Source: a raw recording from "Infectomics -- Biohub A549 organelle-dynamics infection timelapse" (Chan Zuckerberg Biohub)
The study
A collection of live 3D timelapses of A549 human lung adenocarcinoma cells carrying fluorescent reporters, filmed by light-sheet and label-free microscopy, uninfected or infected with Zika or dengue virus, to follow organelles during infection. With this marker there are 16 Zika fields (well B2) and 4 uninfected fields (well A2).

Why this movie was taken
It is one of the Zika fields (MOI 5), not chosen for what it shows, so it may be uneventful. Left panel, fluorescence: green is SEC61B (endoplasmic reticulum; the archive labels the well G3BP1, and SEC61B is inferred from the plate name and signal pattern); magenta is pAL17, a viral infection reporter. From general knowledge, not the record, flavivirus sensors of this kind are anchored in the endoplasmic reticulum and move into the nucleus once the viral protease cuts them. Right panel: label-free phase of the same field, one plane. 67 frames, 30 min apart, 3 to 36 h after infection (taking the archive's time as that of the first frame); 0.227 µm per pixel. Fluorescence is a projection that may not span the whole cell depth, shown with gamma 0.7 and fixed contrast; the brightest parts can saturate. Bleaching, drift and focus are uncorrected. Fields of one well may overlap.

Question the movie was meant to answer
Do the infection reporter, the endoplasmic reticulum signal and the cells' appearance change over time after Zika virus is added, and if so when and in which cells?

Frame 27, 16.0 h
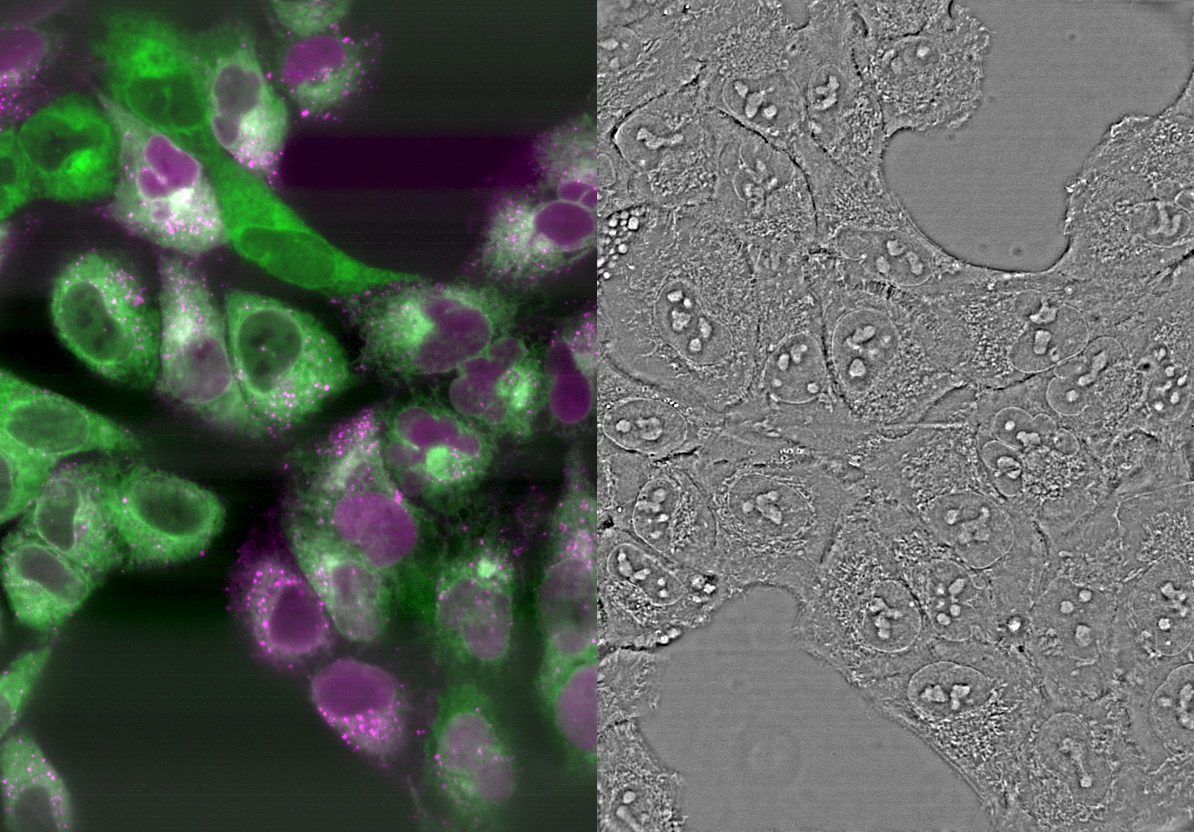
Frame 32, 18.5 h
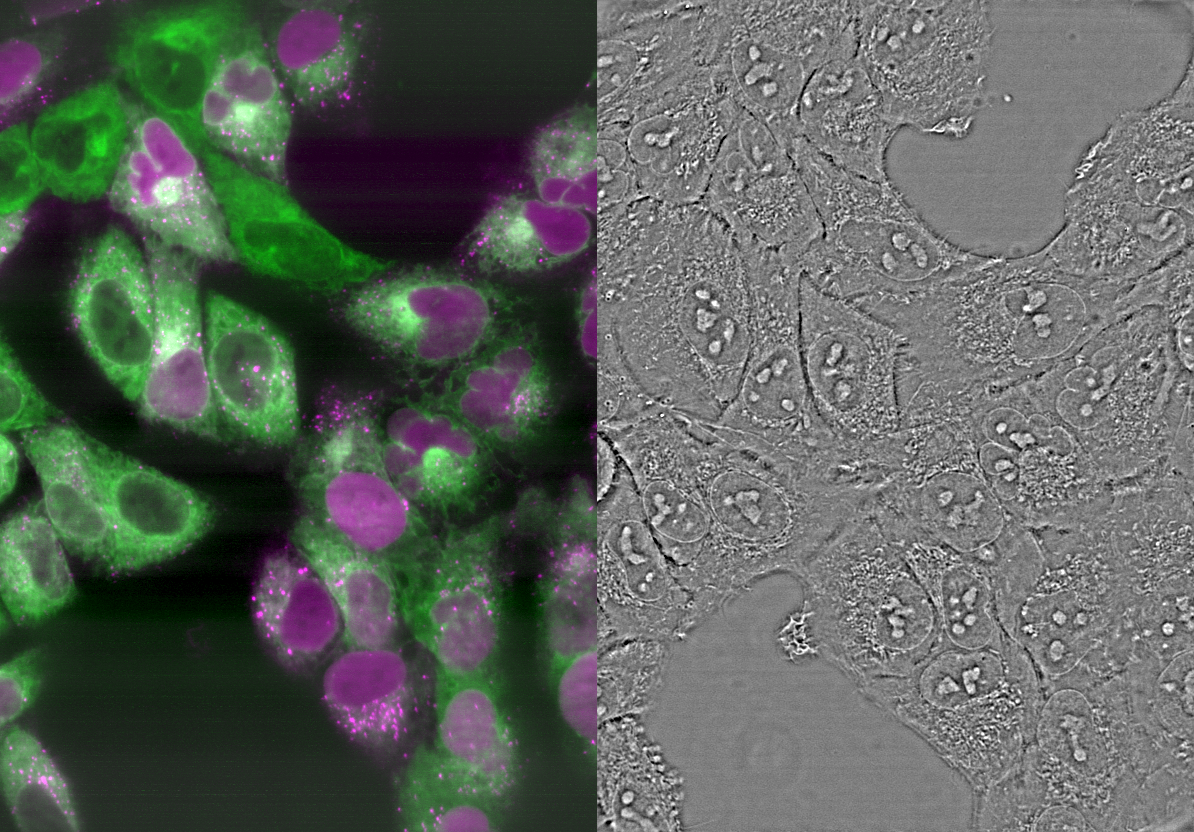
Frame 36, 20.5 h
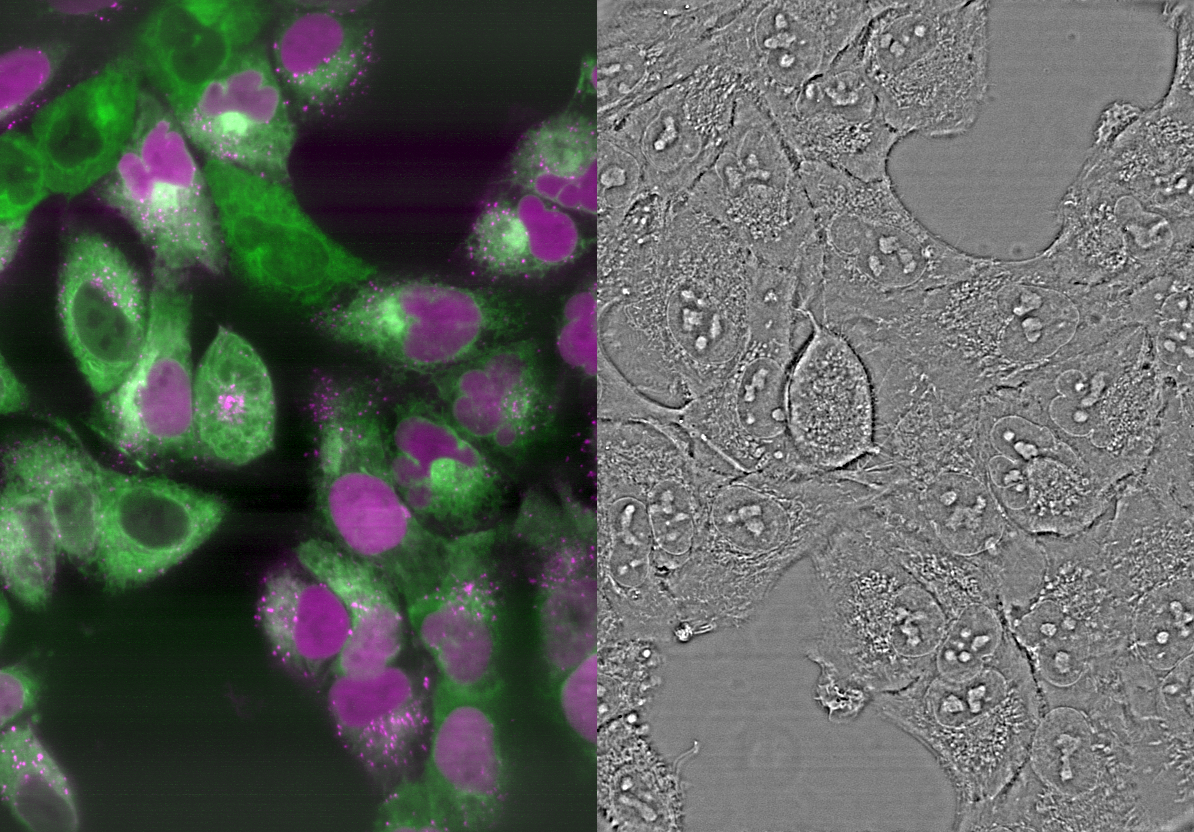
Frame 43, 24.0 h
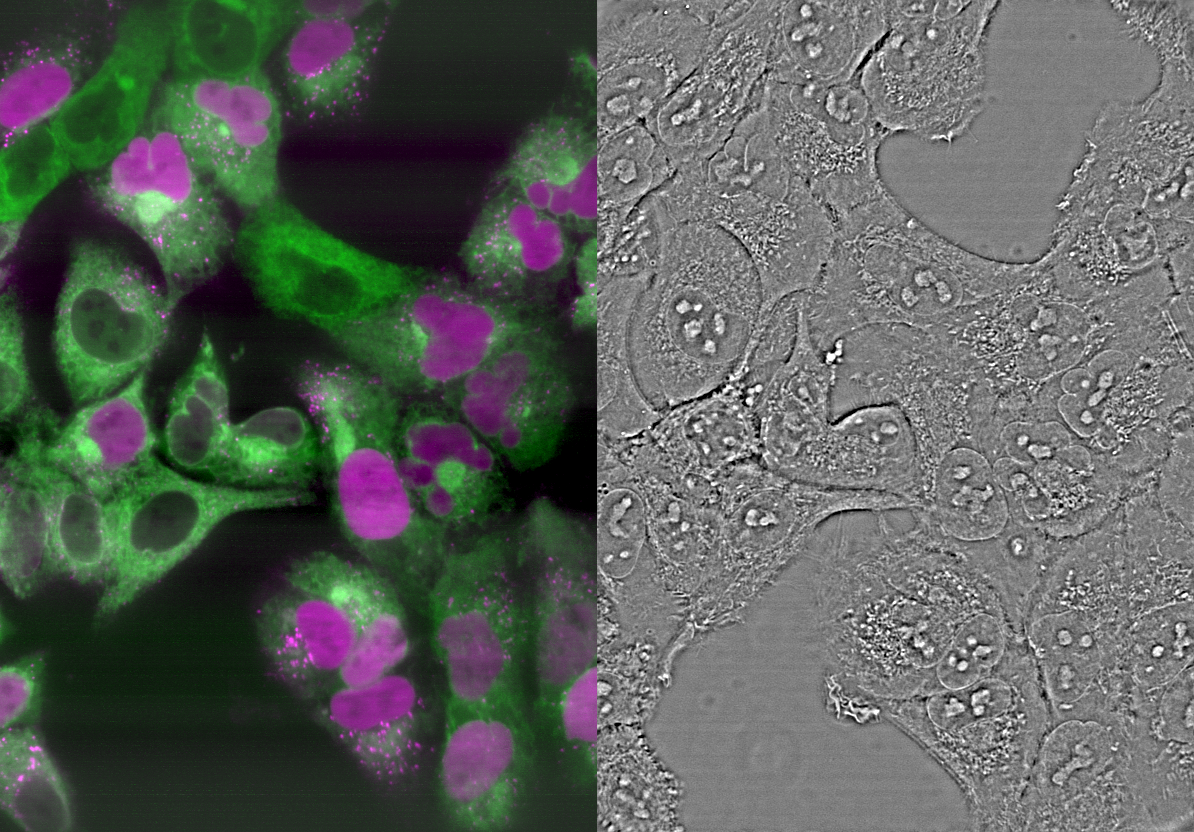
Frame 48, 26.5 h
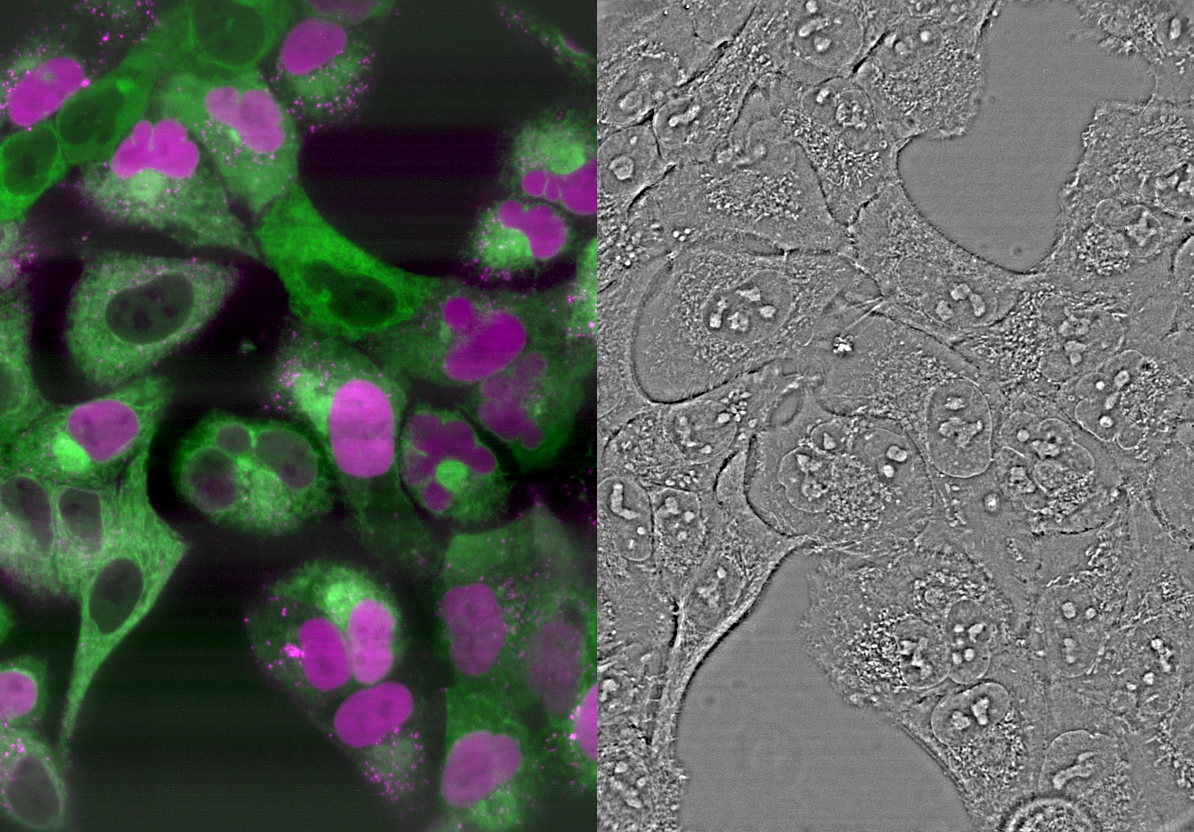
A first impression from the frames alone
Diffuse ER pAL17 seems to drain as nuclear pAL17 rises, but persists in negative neighbours. Seen: at 16-19.5 h the narrow cell's cytoplasm and perinuclear mass carry both SEC61B and diffuse pAL17. By 26-28 h the mass is nearly pure SEC61B and the nucleus is rich in pAL17. The oval-nucleus cell ends in a similar state. The adjacent lower-left pair keeps mixed SEC61B and pAL17 in its cytoplasm with dark nuclei to 36 h. Inference: a reciprocal loss from the ER is what cleavage and release predict, whereas increased reporter expression should brighten both compartments. The neighbours make bleaching alone a weaker explanation. This concerns the diffuse ER pool, not the puncta, whose loss also occurs without virus.

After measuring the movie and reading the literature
Infection sensor leaves the ER for the nucleus
In Zika-infected cultures, all 17 followed cells whose nuclei ended rich in the infection sensor lost sensor from the surrounding membrane network relative to a marker of that network, whereas dark-nucleus neighbours and uninfected cells showed no such consistent loss, as expected of a sensor released by viral cutting.

What is missing comes first: cleavage was not tested. There is no inhibitor, non-cleavable reporter, viral stain or construct map (record).

The observation itself is real. In the narrow cell the perinuclear ER mass goes from mixed (pAL17/SEC61B 0.79) to mostly SEC61B (0.35) between frames 26 and 67 while nuclear pAL17 doubles, 231 to 501. The oval-nucleus cell goes from 0.88 to 0.42 with the nucleus rising 258 to 700 (images). Puncta were suppressed, so this concerns the diffuse pool. The lower-left pair keeps its cytoplasmic pAL17 (236 to 229 by frame 62) and dark nuclei.

I then compared the same cells early and late. In three Zika fields of one well, the ER ratio fell in 17 of 17 cells that ended with pAL17-rich nuclei (median to 0.46 of its start), in 4 of 11 dark-nucleus neighbours (1.22) and in 7 of 16 uninfected cells (1.10). Nuclear gain together with ER loss occurred in 14 of 17; the other three nuclei were already bright and stayed level or fell. No uninfected nucleus gained. At the last frame alone the medians are 0.26, 0.57 and 0.60 in 34 positive, 19 negative and 29 uninfected cells.

Several results run the other way. Absolute ER pAL17 also fell in 7 of 11 neighbours and 11 of 16 uninfected cells, so bleaching or thinning accounts for some loss. In the main movie's last frame the positive and negative cells barely differ (0.30 v 0.33, three negatives). A field-wide ratio mixing all cells overlaps with uninfected fields. "Reciprocal" is too neat: the narrow cell's nucleus brightens before its ER mass dims, and the oval cell's nucleus brightens again after its ER is low. Whole-cell pAL17 was measured in one cell, where it did not rise.

The projection, stripes and saturation distort absolute values, and nuclear regions include signal from above and below. They do not readily explain why the two ER channels diverge only in cells with bright nuclei.

The best explanation is cleavage of an ER-anchored sensor and nuclear import of the released part, an inference at about 88%. This is what such sensors are built to do: FlavER showed the separation in live dengue-infected cells with an inactive-protease control, and a Zika reporter moves to the nucleus in A549 cells. What remains new is a per-cell measure of ER loss, already predicted by the design. It is useful validation, with little new biology.

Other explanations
1. Bleaching or general fading: real (absolute ER pAL17 fold 0.69 in 16 uninfected cells, SEC61B 0.56) but their ratio and that of 11 negative neighbours does not fall (1.10 and 1.22), and it cannot brighten nuclei. About 3% as main cause.
2. SEC61B gathering at the perinuclear mass lowers the ratio without pAL17 loss: it adds to the green look, but absolute ER pAL17 falls in 17 of 17 and SEC61B does not rise on median (0.80). About 4% as main cause.
3. More reporter expression: predicts both compartments brightening; ER fell in 17 of 17. About 1% alone; synthesis continuing on top of cleavage is possible.
4. Projection, thickness, focus and stripes: both channels co-vary in some frames, and nuclear ROIs include cytoplasm above and below. A shifted slab could raise nuclei and dim the ER, but should not change the two ER channels differently only in positive cells. About 4%.
5. Reporter synthesis shut-off with ER-pool degradation and changed nuclear import, without cleavage: untested here. About 5%.

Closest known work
Nearest opened: PMC9640912 (FlavER; passages). ER-anchored NLS reporter plus ER marker, dengue, live U2OS cells. Same: reporter and marker colocalise in uninfected cells; on infection the reporter goes to the nucleus (from about 8 h, half-maximum about 14 h) while the marker stays; no rise in mock; inactive protease abolishes it; cleavage fragment on blots. The caption of Figure 7 suggests it shows the two-channel separation. Different: virus and cell line; it plotted nuclear reporter/ER ratio and ER-marker intensity. I found no plot of ER reporter loss in the passages read.
PMC5850402 (opened by passages): Zika protease reporter in live A549 cells, cytoplasm-to-nucleus movement, rising nuclear/total GFP. Different: reporter described as cytoplasmic; no ER marker in passages read.
PMC12336820 (opened by passages): same FlavER family with inactive-protease control; nuclear signal quantified.
PMC7851548 (Pahmeier 2021): tried, not in the open collection; not read.
Left as new: only a per-cell measure of ER-pool loss with Zika in A549, which the design already predicts.

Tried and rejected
Field-wide ER-dense ratio with two background methods: mixes cell types and overlaps with mock, so not used as proof. Automated nuclear mask reports a 0.34 nuclear share at frame 1 in uninfected other6, probably bright or out-of-focus expressors, so early shares are untrustworthy. Three of 85 cells were excluded from a check for too little SEC61B signal (424, 19, 86 and 543, 68, 93 were pAL17-rich nuclei) or no reporter; three ROIs judged misplaced were dropped after a check. A check pairs early and late cells from views at only a few times, so some identities could be wrong. Focus: green sharpness declines gently (319 to 274), no repeated frames. One earlier-listed case, other4 (420,545), has weak late SEC61B (91), so its ratio is uncertain.

